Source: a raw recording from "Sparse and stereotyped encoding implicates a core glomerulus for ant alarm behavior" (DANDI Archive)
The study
The authors image odour-evoked calcium in the antennal lobe, the brain's first smell centre, of living clonal raider ants (Ooceraea biroi). They ask how alarm pheromones are represented across its glomeruli and how alike this is between individuals.

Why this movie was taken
It is one of many recordings, each of one odour (alarm pheromone, general odorant or paraffin oil control) in one ant; this ant belongs to the general odorant set. A 60-day-old worker expresses GCaMP6s in olfactory sensory neurons (ObirOrco-QF2, 15xQUAS-GCaMP6s), whose axons end in glomeruli; brightness rises with calcium. Right antennal lobe; up is lateral, right is anterior. Ethylpyrazine (48%) is given from 2.3 to 7.3 s. 40 volumes, about 1.2 s apart, 0 to 47.18 s; 0.385 µm per pixel. Left: fluorescence, dim planes brightened. Right: rise over the first two volumes, largest among planes, black 0% or less to white +283%; falls are not shown. Both panels project 8 of 33 planes (35-140 µm deep, 15 µm apart), so depth is lost and structures between planes can be missed. Sideways shifts were cancelled; bleaching and depth drift were not, and movement can cause speckle, patches or bright edges at right.

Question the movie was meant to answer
Does calcium in the antennal lobe change with ethylpyrazine, and if so where, when and for how long?

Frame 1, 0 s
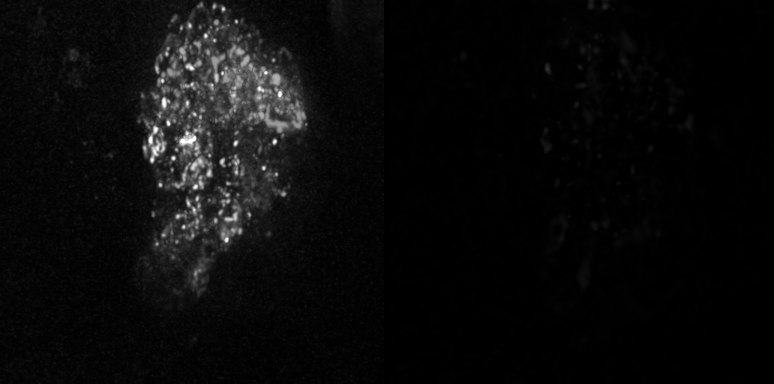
The antennal lobe is at rest, with no odour yet delivered. Olfactory sensory neurons in the antenna send their axons here, and in insects generally those sharing a receptor converge on the same glomerulus, where they contact projection neurons and local interneurons. Clonal raider ants have roughly 500 glomeruli. Only the sensory axons carry GCaMP6s, so the recording reports input to the lobe, not what its unlabelled output neurons make of it.

When an odorant opens Orco-containing receptor channels, the neurons depolarise and spike, and calcium enters their terminals through voltage-gated channels. Ethylpyrazine will test which glomeruli receive such input, and for how long.

Now the labelled axons form a densely packed, elongated lobe, with small bright spots and some ring-like outlines that probably mark axon terminals around glomerular borders. This resting GCaMP6s signal is uneven, but it mixes indicator amount, axon density and baseline calcium, so a bright glomerulus need not be an active one. The rise map is almost black, with only faint scattered flecks and no coherent glomerulus lit. That is partly built in, because this volume belongs to its own baseline; the flecks are probably noise or slight movement, though small spontaneous fluctuations remain possible.

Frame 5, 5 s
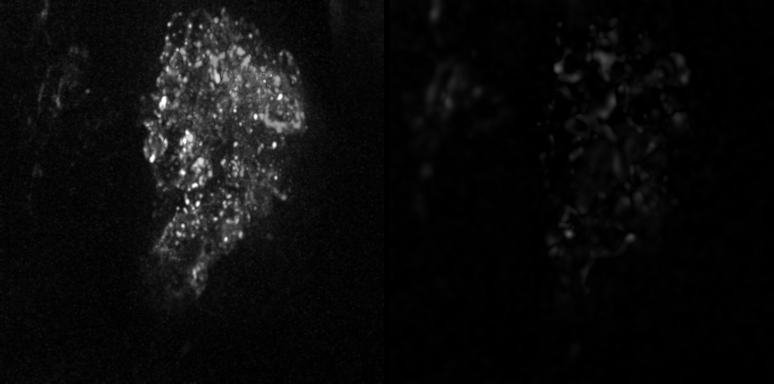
The brain is already shifting in depth before ethylpyrazine arrives and keeps shifting afterwards, so a calcium response cannot yet be separated from movement. The terminals rearrange as much between the two odour-free volumes as between the second of these and the first volume at odour onset; because those two volumes form the baseline, the rise map hides the earlier shift. From about odour onset, small rises appear across much of the lobe, many as crescents and flecks. At the same time, the resting anatomy changes: ring-like outlines at the posterior and anterolateral edges sharpen, while individual spots appear or vanish. Calcium entry should brighten existing terminals rather than redraw their outlines. By 5 s, thin strands outside the lobe, posterior to it, also come into view, which fits tissue entering the imaged planes better than glomerular input. Muscle contraction or haemolymph pumping could cause such a shift, and neither odour nor its airflow was needed to start it.

Some sensory terminals may still be responding underneath. A compact lateral patch persists from 4 to 5 s, whereas medial rises peak around 4 s and weaken while odour is still on. Adaptation could do that, but so could further movement. No whole glomerulus rises strongly and cleanly.

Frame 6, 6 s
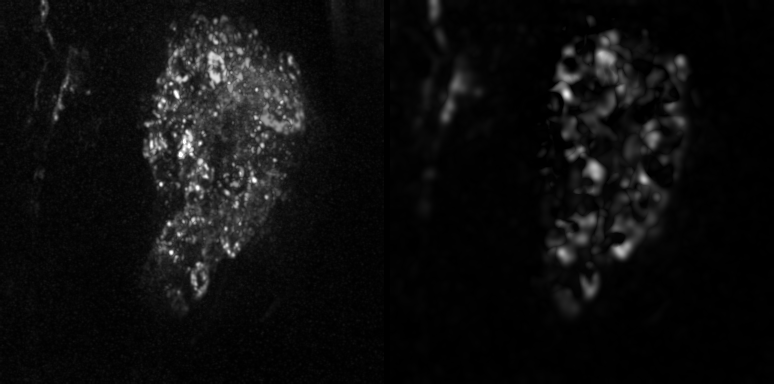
The brain moves much further in depth between 5 and 6 s, and this shift explains most of the sudden rise across the lobe. Different glomeruli now lie in the imaged planes: a ring-like outline sharpens at the medial tip, the anteromedial border fills out, and many earlier axon-terminal spots are lost. The strands posterior to the lobe, perhaps tracheae or stray neurites, brighten and sharpen in the same step, although they lie outside the glomeruli.

The rises form a mosaic of patches, crescents and rims beside areas with no rise or a fall. Displaced tissue would produce that pattern, whereas odour-driven input should brighten particular glomeruli in place. The lateral patch I had considered a possible response strengthens, but a ring outline appears at the same spot, which weakens that reading. Ethylpyrazine is still flowing, so real calcium entry may be hidden underneath. The ant is probably moving or contracting muscle, though whether the odour provoked it is unknown.

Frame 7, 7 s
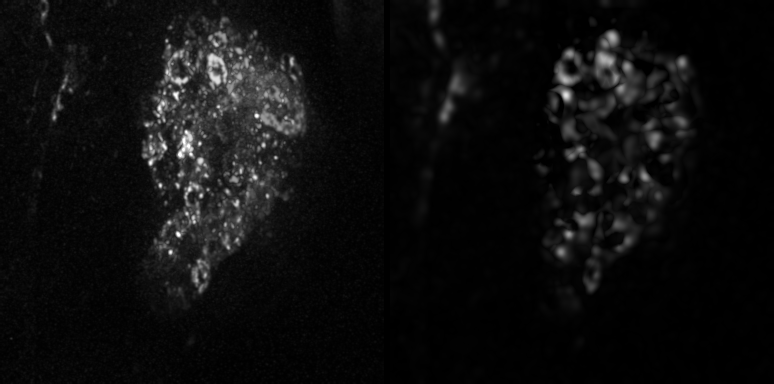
The antennal lobe keeps shifting through the imaged planes as odour delivery ends, but less than in the previous step. Posterolaterally, a partial outline closes into a full ring around a dark core, and the rise map now shows the same hollow ring. Other ring outlines sharpen at the lateral edge and halfway along the posterior border. Near the middle of the lobe, a solid rise breaks into a crescent and spots. In honeybees and several other insects, sensory axons end mainly in a glomerulus's outer layer. A plane through its middle would therefore show a ring and one grazing its surface a patch, so these changes probably reflect different levels of glomeruli rather than new calcium entry.

The anteromedial patch largely disappears, while several lateral, anterior and posterior rises persist. Persistence would fit sustained input, but also tissue held in its new position: the strands outside the lobe stay elevated too, though slightly dimmer. Ethylpyrazine input remains unresolved.

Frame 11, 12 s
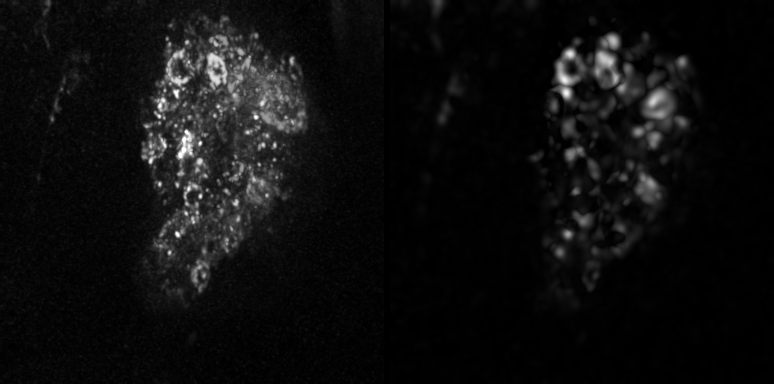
Two groups of sensory terminals now look like the best candidates for genuine calcium input, although they brighten mainly after ethylpyrazine delivery ends. One compact anterolateral region, about glomerulus-sized, climbs from fragments at 8 s to an almost filled patch by 12 s. A second, along the anterior border midway between the lateral and medial ends, starts as weak, broken rises at 8 s and becomes a coherent patch. In the anatomy, terminals fill in at both sites while most neighbouring rings and spots stay put.

The strands outside the lobe and the medial ring lose much of their rise over the same interval. Movement therefore continues, and could still bring these two regions into the imaged planes, but a shared shift explains such local growth less easily.

GCaMP6s reports calcium slowly, yet a rise lasting seconds past delivery suggests lingering odour, prolonged receptor firing or an offset response. A later decay in place would strengthen the calcium reading. The older posterolateral rings persist, probably still displaced tissue.

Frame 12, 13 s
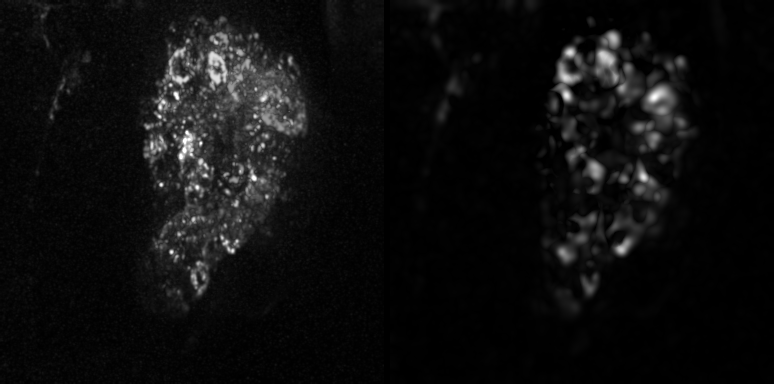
The brain moves again, about 6 s after ethylpyrazine delivery ends, and this time mostly the medial and central lobe is redrawn. Within one volume, a ring outline in the central-posterior lobe breaks up, a curved outline emerges across the medial third, and new terminal spots appear along the anteromedial border. New rises there are angular or wrapped around dark holes, and the medial ring's rise becomes a V, so tissue entering the planes explains this better than late calcium input. The strands outside the lobe stay about as bright as before, so this shift does not simply repeat the one at 6 s.

The anterior-border candidate now looks less coherent: its patch splits into spots and a sharp, brighter wedge, rather than decaying evenly in place. The anterolateral terminals keep their outline and strengthen further, the brightest going from about a 230% to a 280% rise, so they remain the better candidate, still without a decay.

The lateral rings barely change. The brain may be tilting or deforming, or a brief twitch may have caught only the planes being scanned at that moment.

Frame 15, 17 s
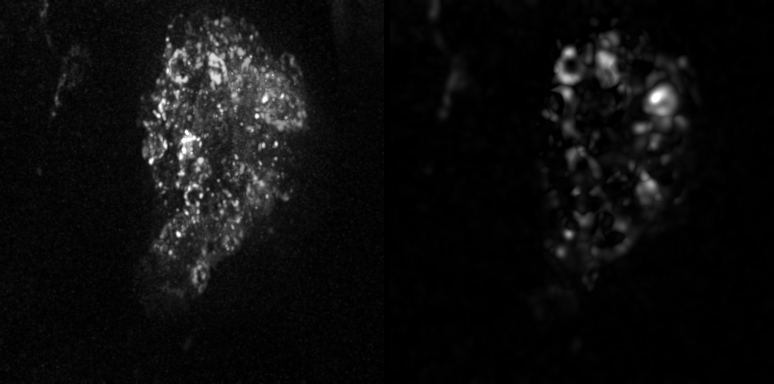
The brain seems to settle partly back after the 13 s shift, while sensory terminals in the anterolateral region brighten further, about 10 s after ethylpyrazine delivery ended. Most central and medial rises fade, the medial ring's V nearly disappears, and the broken central-posterior ring closes again. Recovery of both outline and brightness fits tissue returning towards its earlier depth better than decay of an odour response. It is incomplete: the outside strands remain visible, and another ring emerges anteromedially.

In the anterolateral region the rise keeps its outline but concentrates in one spot, which reaches the top of the map's scale, and a few terminals become conspicuous by 16 to 17 s. Local calcium entry now explains this best, because the climb has been steady since about 8 s through more than one brain position; bright terminals drifting into the plane could still add to it. Such slow growth can follow a brief pulse: in another ant given ethylpyrazine, whose brain hardly moved, one anterolateral glomerulus also began to rise at 7 to 8 s and was still climbing at 17 s. Lingering odour or prolonged receptor firing could sustain it. The anterior-border region regains a compact patch, so its splitting at 13 s was probably movement and does not rule it out. The posterolateral ring persists, as expected of displaced tissue.

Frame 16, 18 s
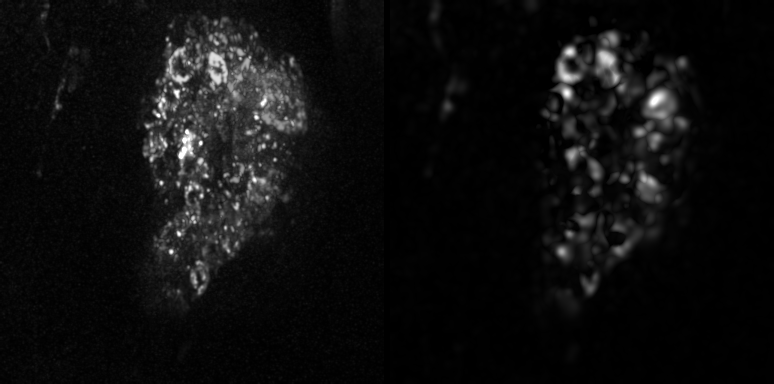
The brain shifts through the imaged planes again, about 11 s after ethylpyrazine delivery ended, and largely repeats the 13 s displacement. The central-posterior ring that had closed breaks up again, the anteromedial ring loses its outline, and the medial ring's rise returns as a V. Patches and crescents strengthen in the central and medial lobe while the outside strands change form. Such a return of the same pattern suggests tissue moving back and forth between similar positions, perhaps through intermittent muscle contraction or haemolymph pumping, better than a second wave of calcium input without odour.

In the anterolateral region, the brightest spot shrinks slightly and fewer terminals stand out, though the patch keeps its outline. Falling calcium could do this, but the shift alone could too, so it is not yet the decay that would support a response. The anterior-border patch stays compact this time, whereas it split at 13 s, so the two movements are not identical there.

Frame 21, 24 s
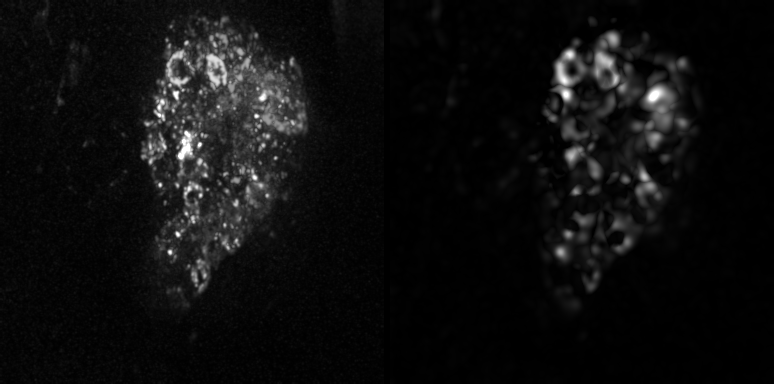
The antennal lobe holds near its displaced position for several volumes, then shifts through the imaged planes again, strongest between 23 and 24 s. In that last step, the lateral rise beside the posterolateral ring opens from a nearly solid patch into a ring around a dark core, as expected if the plane now cuts deeper through that glomerulus, and the outside strands dim.

The anterior-border patch brightens by nearly half to 21 s, then drops back within one volume, before the larger shift, and breaks into a wedge and spots by 24 s. The break-up resembles the one at 13 s and coincides with the shift, so movement explains it better than calcium decay. The earlier swell and drop came while the rest of the lobe changed little; a brief calcium increase could do that, but so could a slight local change of depth. The site therefore stays a candidate, though an uncertain one.

The anterolateral terminals stay bright, nearly 17 s after odour ended. The slight shrinkage at 18 s did not continue, so it was not the start of decay. They keep their rise through positions that redraw the rest of the lobe, so a calcium plateau from persistent firing or lingering odour is more likely than terminals merely held in the plane. Their brightest part is at the top of the map's scale, so small changes there would not show.

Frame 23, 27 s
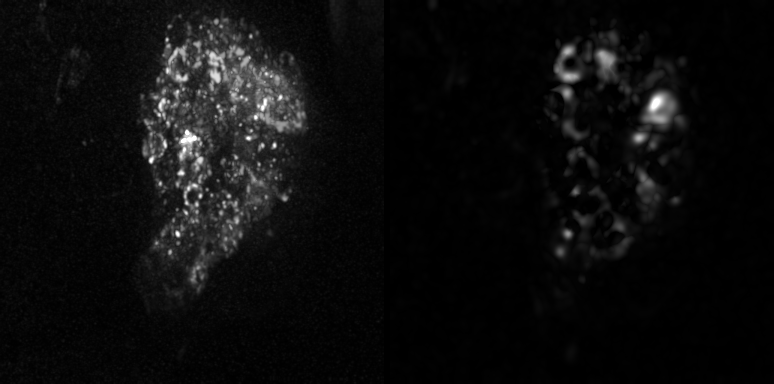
The antennal lobe changes little to 25 s, then shifts abruptly through the imaged planes by 27 s, probably back towards its pre-odour depth. Rises fade across most of the central and medial lobe, the medial V disappears, and the outside strands, already dim, fade further. Outlines are redrawn in the same step: the medial ring loses definition and a posterior-edge ring sharpens. Such broad, sudden loss fits tissue moving back better than calcium clearing from many glomeruli at once. Recovery is incomplete, because the posterolateral ring persists while the ring beside it becomes a patch again.

The anterolateral terminals stay bright and their patch fills in while almost everything else falls, so a single shared displacement explains them poorly. Prolonged local calcium becomes more likely. However, the bright spot slides medially while the posterolateral ring moves slightly laterally, so the lobe is probably deforming, and local movement could still contribute to this rise nearly 20 s after odour ended.

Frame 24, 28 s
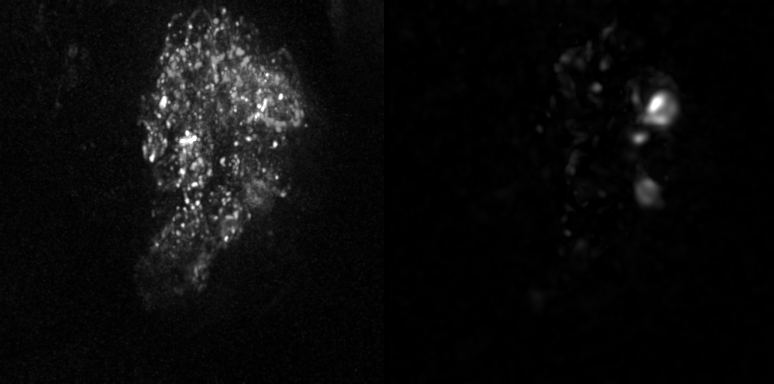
The brain snaps back close to its pre-odour depth, and that uncovers what is probably genuine calcium in a few sensory terminals about 21 s after ethylpyrazine ended. Rises vanish across most of the lobe within one volume. Even the stubborn posterolateral ring and the patch beside it nearly disappear, while the central-posterior ring outline is lost and the outside strands fade. So many glomeruli returning to baseline together fits tissue realigning, and confirms that most earlier rises were displacement.

The anterolateral terminals keep their bright core and surrounding patch, together about 12 µm across, as does a small spot medial to them. In the anatomy the neighbouring border and spots are back in their 0 s arrangement, yet a streak of terminals beside them is newly bright. The anterior-border terminals form a compact, glomerulus-sized patch instead of fragments, with a rise of about 80%. At a similar lobe position during the first half of odour delivery, this patch had risen only about 15% and the core less than 15%. Both have therefore gained signal that realignment does not remove, and calcium explains it best.

The core began its climb at about 8 s, soon after delivery, so a delayed response to ethylpyrazine kept up by lingering odour or prolonged firing is plausible. The anterior patch's start was mixed with movement, and one trial alone cannot prove the link for either. Residual local displacement is possible.

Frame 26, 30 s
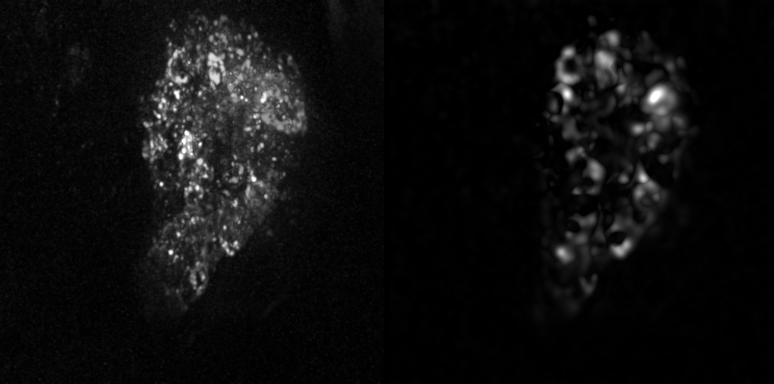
The brain holds near its pre-odour position to 29 s, then jumps through the imaged planes within one volume, about 23 s after ethylpyrazine ended. During the brief hold, the anterolateral core, the small spot medial to it and the compact anterior-border patch stay in place while the rest of the lobe remains near baseline. This supports local calcium in those terminals, though both larger patches shrink a little, too little to call decay.

By 30 s, the posterolateral ring's hollow rise and the medial V return, and crescents and dark-centred patches spread across the lobe. Their familiar shapes fit glomeruli revisiting an earlier displaced position, not new odour input. The strands outside the lobe show almost no rise this time, so the match is probably incomplete.

The anterior-border patch breaks into a wedge and partial ring, so this fragmentation seems to follow displacement rather than calcium clearance. The anterolateral core persists through the jump, but its link to ethylpyrazine remains unproven.

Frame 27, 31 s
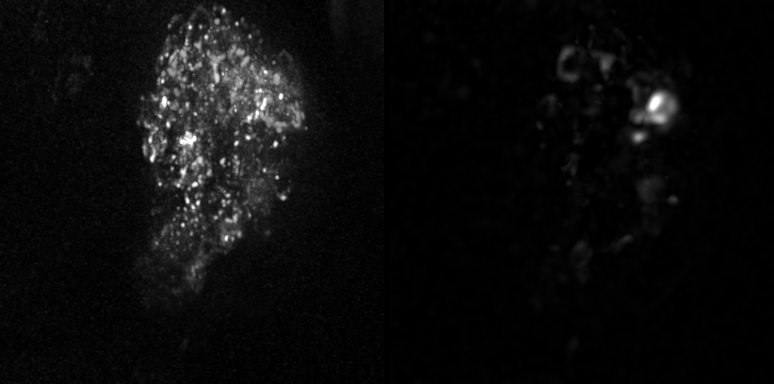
The brain swings back close to its pre-odour depth about 24 s after ethylpyrazine ended, and the rises across the central and medial lobe collapse within one volume. The medial V and the dark-centred patches nearly vanish, while the posterolateral ring shrinks to a faint, broken arc. This second matching return strengthens the view that the 30 s pattern was displaced glomeruli rather than odour input.

The anterolateral terminals keep their bright core, and the rise at the patch's medial edge strengthens, even though the outlines around them are redrawn. The small spot medial to them also stays. Surviving repeated swings in both directions favours sustained calcium in a few terminals, although local deformation could still contribute.

The anterior-border wedge and partial ring give way to a compact but dim patch. Its calcium may be falling, but incomplete realignment could also dim it. The core's steady climb from about 8 s fits a delayed response to ethylpyrazine, whereas the anterior patch's start was too mixed with movement to be timed.

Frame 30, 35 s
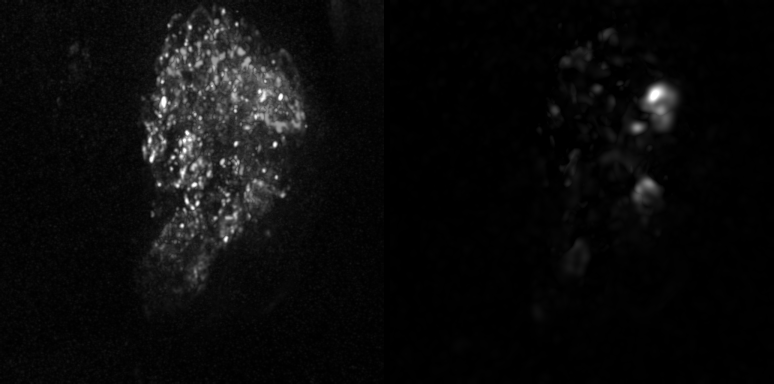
The anterior-border terminals recover about 28 s after ethylpyrazine ended, without a new odour pulse. Their patch brightens sharply by 33 s, stays compact at 34 s, then becomes slightly dimmer and uneven, and axon terminals become clearer at the same site in the anatomy. This regain means the dimness at 31 s was probably incomplete realignment rather than falling calcium. A fresh burst of spontaneous input is possible but less likely, because the brain was moving.

That movement shows at 33 s, when the posterolateral ring closes and hollow rims appear down the posterior and central lobe. By 34 s most have collapsed again, the familiar sign of displaced glomeruli returning.

The anterolateral core and the small spot medial to it persist throughout, which still favours sustained calcium there. A dimmer patch joins the core's medial side in that same 33 to 34 s step and remains, probably neighbouring terminals entering the plane rather than calcium spreading. No decay links any site to ethylpyrazine.

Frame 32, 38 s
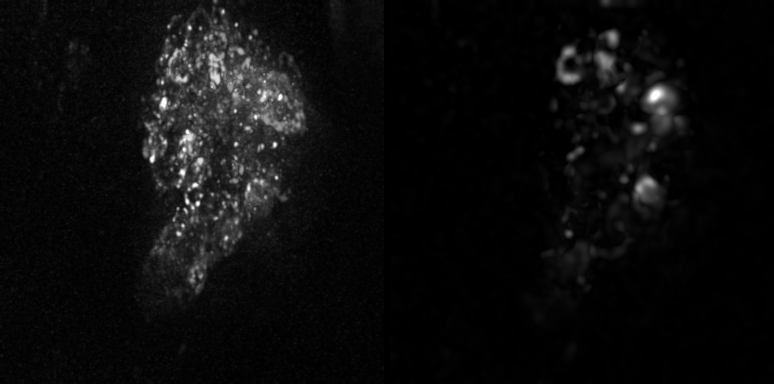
The brain shifts through the imaged planes again between 36 and 38 s, about 30 s after ethylpyrazine ended. At 36 s most of the lobe is still near baseline. One volume later the posterolateral rise is a thick ring around a dark core, its neighbour is a patch, and a ring outline sharpens in the medial lobe. These repeat earlier displacement shapes, so new odour input is unlikely.

The anterolateral core and the small spot beside it slip medially together by nearly 3 µm at 36 s and return by 38 s. The terminal outlines around them stay almost still, within about 0.5 µm, and the anterior-border patch makes only a slight medial shift in step. The planes are therefore probably cutting the same active terminals at another level, rather than the tissue sliding sideways. That fits sustained calcium in terminals that extend through depth. The dimmer patch beside the core fades at 36 s and reappears with the shift, supporting tissue entering the plane rather than spreading calcium.

The anterior-border patch brightens unevenly along its lateral side but stays whole, so displacement does not always fragment it. Neither site shows a clear decay over this interval.

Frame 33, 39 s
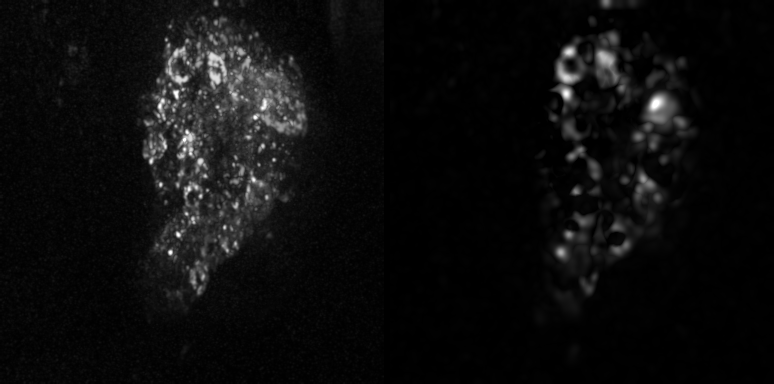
The brain shifts further through the imaged planes, about 32 s after ethylpyrazine ended, and displaced glomeruli again account for most of the new rises. Dark-centred patches and crescents spread down the posterior, central and medial lobe, the medial V returns, and the posterolateral ring brightens. In the anatomy, outlines are redrawn in the same step, including a ring that emerges in the posterior part of the central lobe. This resembles the 30 s jump, and the outside strands again show almost no rise.

The anterior-border patch breaks into a wedge and spots, so its loss of brightness need not mean calcium is clearing. The anterolateral core stays bright but slips medially by about 3 µm with its small neighbouring spot, while the outlines around them barely move, as expected if the planes now cut those terminals at another level. The dimmer patch beside the core breaks into spots, again suggesting terminals crossing the plane. Sustained calcium in the core remains likely, still without a clear decay.

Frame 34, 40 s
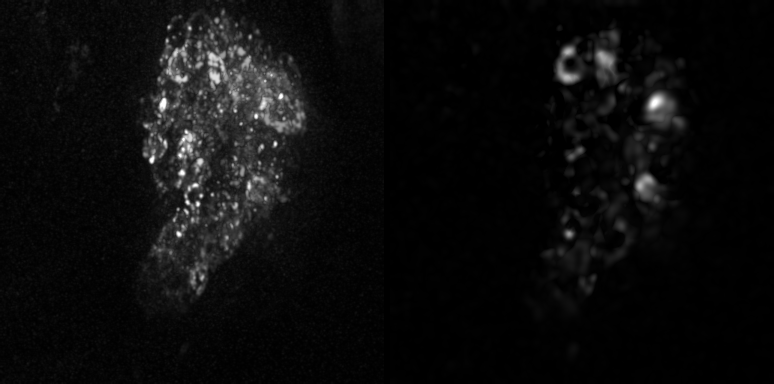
The brain swings partway back about 33 s after ethylpyrazine ended, and displaced glomeruli leave the imaged planes again. Most crescents and dark-centred patches in the central and medial lobe fade within one volume, and the medial V dims. The posterolateral ring and the patch beside it lose only a little, so the lobe probably stops at an intermediate position, much like that at 38 s, rather than its pre-odour depth.

The anterior-border terminals reassemble from a wedge and spots into one compact, brighter patch while the rest of the lobe falls. This repeats earlier returns and confirms that the break-up at 39 s was displacement, not calcium clearing. The anterolateral core stays bright in place, whereas the spots medial to it fade, as expected of terminals crossing the plane. Sustained calcium at these two sites remains plausible. Neither shows a clear decay here, and only the core's start, at about 8 s, can be read from the movie.

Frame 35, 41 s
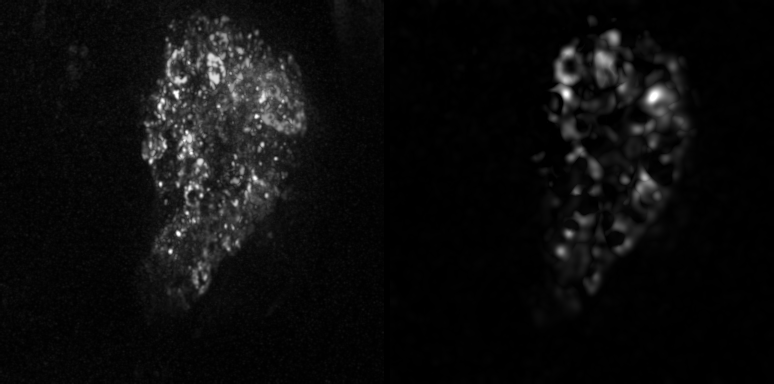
The brain jumps back through the imaged planes about 34 s after ethylpyrazine ended, so displaced glomeruli again cause most of the new rises. Within one volume, crescents and dark-centred patches spread from the lateral to the medial lobe, a rim brightens along the anterior edge, and a ring outline emerges near the lateral tip. The most intense new rise, just medial to the posterolateral ring, is wedge-shaped and borders a dark hole. There, one bright terminal spot vanishes in the anatomy as another appears anterolateral to it, so terminals probably moved rather than filled with calcium.

The anterior-border patch breaks into a wedge and partial ring, as at 30 and 39 s. The anterolateral core stays bright but slips laterally by about 2.5 µm, although the outlines around it stay almost still, so the planes are probably cutting the same terminals at another level. Sustained calcium in the core remains likely, but neither site shows a clear decay over this step.

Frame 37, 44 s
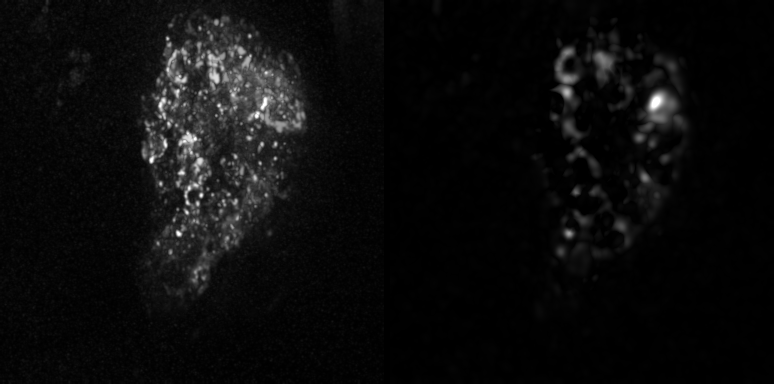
The brain shifts a little further to 42 s, then jumps by 44 s, about 37 s after ethylpyrazine ended, so most displaced glomeruli leave the imaged planes. At 42 s the posterolateral ring brightens and its neighbour opens around a dark core. One volume later that core closes, the medial V vanishes and most central crescents fade. The posterolateral ring stays, so the return is incomplete. The strands outside the lobe sharpen in the anatomy, suggesting a somewhat different resting position from earlier returns.

The anterolateral core dims slightly, then becomes intense as everything else falls, slipping medially across the interval. A few terminals and a nearby curved border sharpen there in the anatomy, so bright terminals probably entered the plane, although a local calcium rise cannot be excluded.

The anterior-border patch fills in by 42 s but then shrinks to a faint wedge instead of reassembling as it did at 40 s. Calcium may finally be falling there, but the different position is an equally good explanation, so this is not yet decay of an odour response.

